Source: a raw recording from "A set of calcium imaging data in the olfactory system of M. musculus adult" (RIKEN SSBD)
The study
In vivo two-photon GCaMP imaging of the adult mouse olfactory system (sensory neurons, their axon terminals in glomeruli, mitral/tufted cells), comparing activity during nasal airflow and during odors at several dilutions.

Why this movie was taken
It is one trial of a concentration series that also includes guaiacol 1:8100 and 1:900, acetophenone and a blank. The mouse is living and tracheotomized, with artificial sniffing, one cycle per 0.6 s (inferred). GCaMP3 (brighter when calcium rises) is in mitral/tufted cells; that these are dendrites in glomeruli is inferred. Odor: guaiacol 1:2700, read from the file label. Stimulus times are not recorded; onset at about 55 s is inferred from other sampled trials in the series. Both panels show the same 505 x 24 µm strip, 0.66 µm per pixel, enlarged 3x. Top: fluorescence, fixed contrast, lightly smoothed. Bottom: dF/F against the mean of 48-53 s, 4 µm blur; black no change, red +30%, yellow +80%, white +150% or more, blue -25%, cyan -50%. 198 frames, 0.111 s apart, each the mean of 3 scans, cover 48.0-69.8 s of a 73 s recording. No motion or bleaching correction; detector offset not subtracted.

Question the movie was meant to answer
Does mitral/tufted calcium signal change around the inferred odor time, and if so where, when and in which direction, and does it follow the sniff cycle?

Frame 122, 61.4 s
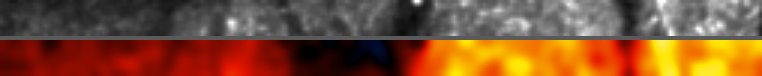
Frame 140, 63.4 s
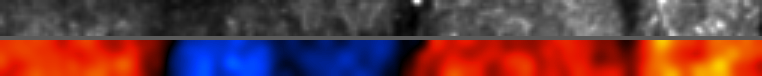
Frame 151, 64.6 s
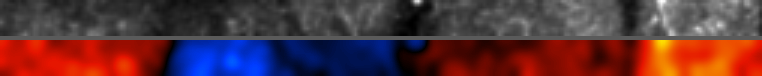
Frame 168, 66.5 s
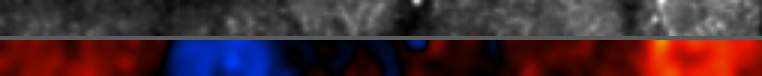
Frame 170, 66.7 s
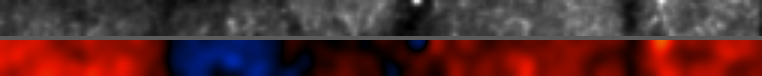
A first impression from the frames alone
Excited dendrites switch within about one sniff to roughly 8 s of calcium below pre-odor level. Seen: the starlike patch repeats 20-45% sniff cycles up to about 61.1 s, crosses baseline near 61.6 s, is 15-20% low by 62.1-63.4 s, and is still partly low at 69.8 s. The suppression respects the patch border and outlasts most of the excitation elsewhere. The broad patch and the tufts beyond the narrow gap were excited as much or more and do not undershoot, so excitation alone is not enough. Inference: candidates are loss of tonic or airflow drive in that receptor's axons (receptor-neuron after-hyperpolarization or presynaptic inhibition), lasting interneuron inhibition, or calcium-activated potassium current in the mitral/tufted cells. Detector offset is not subtracted, so the true fractional drop is probably larger.

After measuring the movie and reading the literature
Some odor-excited glomeruli go quiet after odor ends
In one mouse, when guaiacol ended, output-cell calcium in one glomerulus it had excited fell within about one sniff to below its pre-odor level, and its sniff-locked signal shrank for at least 8 seconds (3 of 3 trials); a neighbour did the same after another odor (1 trial).

First the limits. The cause was not tested: there is no recording of receptor-neuron activity, glutamate or voltage, no drug, and no change of airflow or odor duration. Everything comes from one mouse and about five patches, taken to be glomeruli.

A glomerulus gathers axons of one receptor type, and its mitral/tufted dendrites are active in clean air, partly because nasal airflow drives receptor neurons. The reader saw one patch flip from excited to below baseline when guaiacol ended. That is real. In the main movie it averages +33% during odor, is above +25% at 61.28 s, crosses zero at 61.73 s, is below -10% at 61.95 s and is still about -10% at the end. It repeats in 3 of 3 guaiacol trials and is absent in the blank (-0.8%). Motion, blur, averaging and baseline choice do not produce it: neighbours move oppositely, and the gray panel with an eroded region shows it too. The excerpt does hide the end of recovery.

The other movies add two things. The sniff-locked oscillation shrinks with the level in 4 of 4 undershoot events, by 60-78%, though it stays above noise. And the odors swap roles: acetophenone inhibits the star patch, which recovers at once, and excites the V patch, which then undershoots to -17.5% (1 of 1 trial). So the after-effect follows a patch's own excitation.

It is not a general result of excitation: 4 of 10 strongly excited patch-trials undershoot, and the 6 broad and right events do not. Those patches have little sniff modulation to lose, and in guaiacol baseline modulation predicts the post-odor level (rho -0.52 to -0.62), but in acetophenone it does not (-0.06). Lingering excitation may mask undershoots. The V patch dips briefly after only 7-14% excitation by guaiacol. Depth barely depends on dilution. Sniff amplitude and level fall along one trend, so a nonlinear indicator at lower calcium could explain the lost rhythm.

My reading, about 50%, is that these patches lose ongoing excitatory drive, most simply through receptor-neuron adaptation. Intraglomerular or presynaptic inhibition (22%) is open. Lateral inhibition from the late left patch (12%) fits the residual correlations in part, but that patch rises at 60.07 s in the 1:900 trial while the star stays at +40%.

The record has no paper text; Iwata et al. 2017 is only the probable source. The nearest opened paper, PMC8059884, ties suppressed mitral/tufted calcium to reduced glutamate, and PMC4585128 ties habituation to the periphery. What is left is the odor-swapped, multi-second undershoot with reduced sniff rhythm: a new case of a known kind.

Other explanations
- Presynaptic or intraglomerular inhibition (GABA-B, D2, periglomerular): about 22%, not excluded; would be border-limited and reduce sniff modulation. Against: fitted tau 12-18 s is long for it (inference; fit poorly constrained).
- Lateral inhibition from the late-onset left patch: about 12%. For: timing at offset; residual star-left correlation -0.53, -0.37, -0.19. Against: at 1:900 left exceeds +10% at 60.07 s while star is +39.6%; V undershoots after acetophenone with left only about +7%.
- Calcium-activated K+ current in mitral/tufted cells: about 9%. Against: 6 of 10 strongly excited events lack it, though masking is possible.
- Lingering odor or valve flow: about 5%. Blank star dips -6.3% in the odor window but is -0.8% afterwards; lingering odor untested.
- Optical or processing artefact: about 2%.

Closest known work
Nearest: PMC8059884 (opened, passages). Same: suppressed mitral/tufted calcium in glomeruli nearly always accompanies reduced glutamate, attributed possibly to receptor-neuron adaptation, receptor inhibition or lost tufted drive. Differs: scoring window ends 500 ms after odor offset; no long undershoot after excitation in passages read. Left as new: odor-swapped, multi-second post-excitation undershoot with reduced sniff modulation.
PMC4585128 (opened, passages): 30 s odor lowers later glomerular odor responses via peripheral adaptation; not basal activity below baseline.
PMC13116878 (opened, passages): basal glomerular activity depends on receptor spiking and airflow; no post-excitation undershoot in passages read.
PMC7198493 (opened, passages): receptor-neuron mechanical responses need cAMP, with a depressed phase scored after a puff; slices.
PMC3578271 (opened, passages): OFF and inhibited juxtaglomerular cells; not output dendrites after excitation.
PMC6597857 (opened, passages): rare inhalation-linked suppression.
PMC3610170, PMC6397952: opened, no such result in passages. PMC11908152, PMC4219419: no match to searched words.

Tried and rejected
- Motion: at most 0.15 px in main; acetophenone trial shifts 0.8-1.25 px, but an eroded V region still gives -29.7% (gray).
- Processing: averaging 3 scans gives 0.111 s frames, 5.4 per sniff, enough for the rhythm; 4 µm blur is far below patch width; fixed 48-53 s baseline, which the blank returns to. The less processed gray panel shows the same drop and reduced modulation (-28 to -37%). The 48-69.8 s excerpt hides full recovery and limits tau.
- General rule 'excited glomeruli undershoot': rejected, 4 of 10.
- Rule 'sniff modulation predicts undershoot': holds in guaiacol, fails in acetophenone.
- Separating sniff coupling from calcium level: tried, not separable.
- First registration script failed on a library option; rerun in a check.

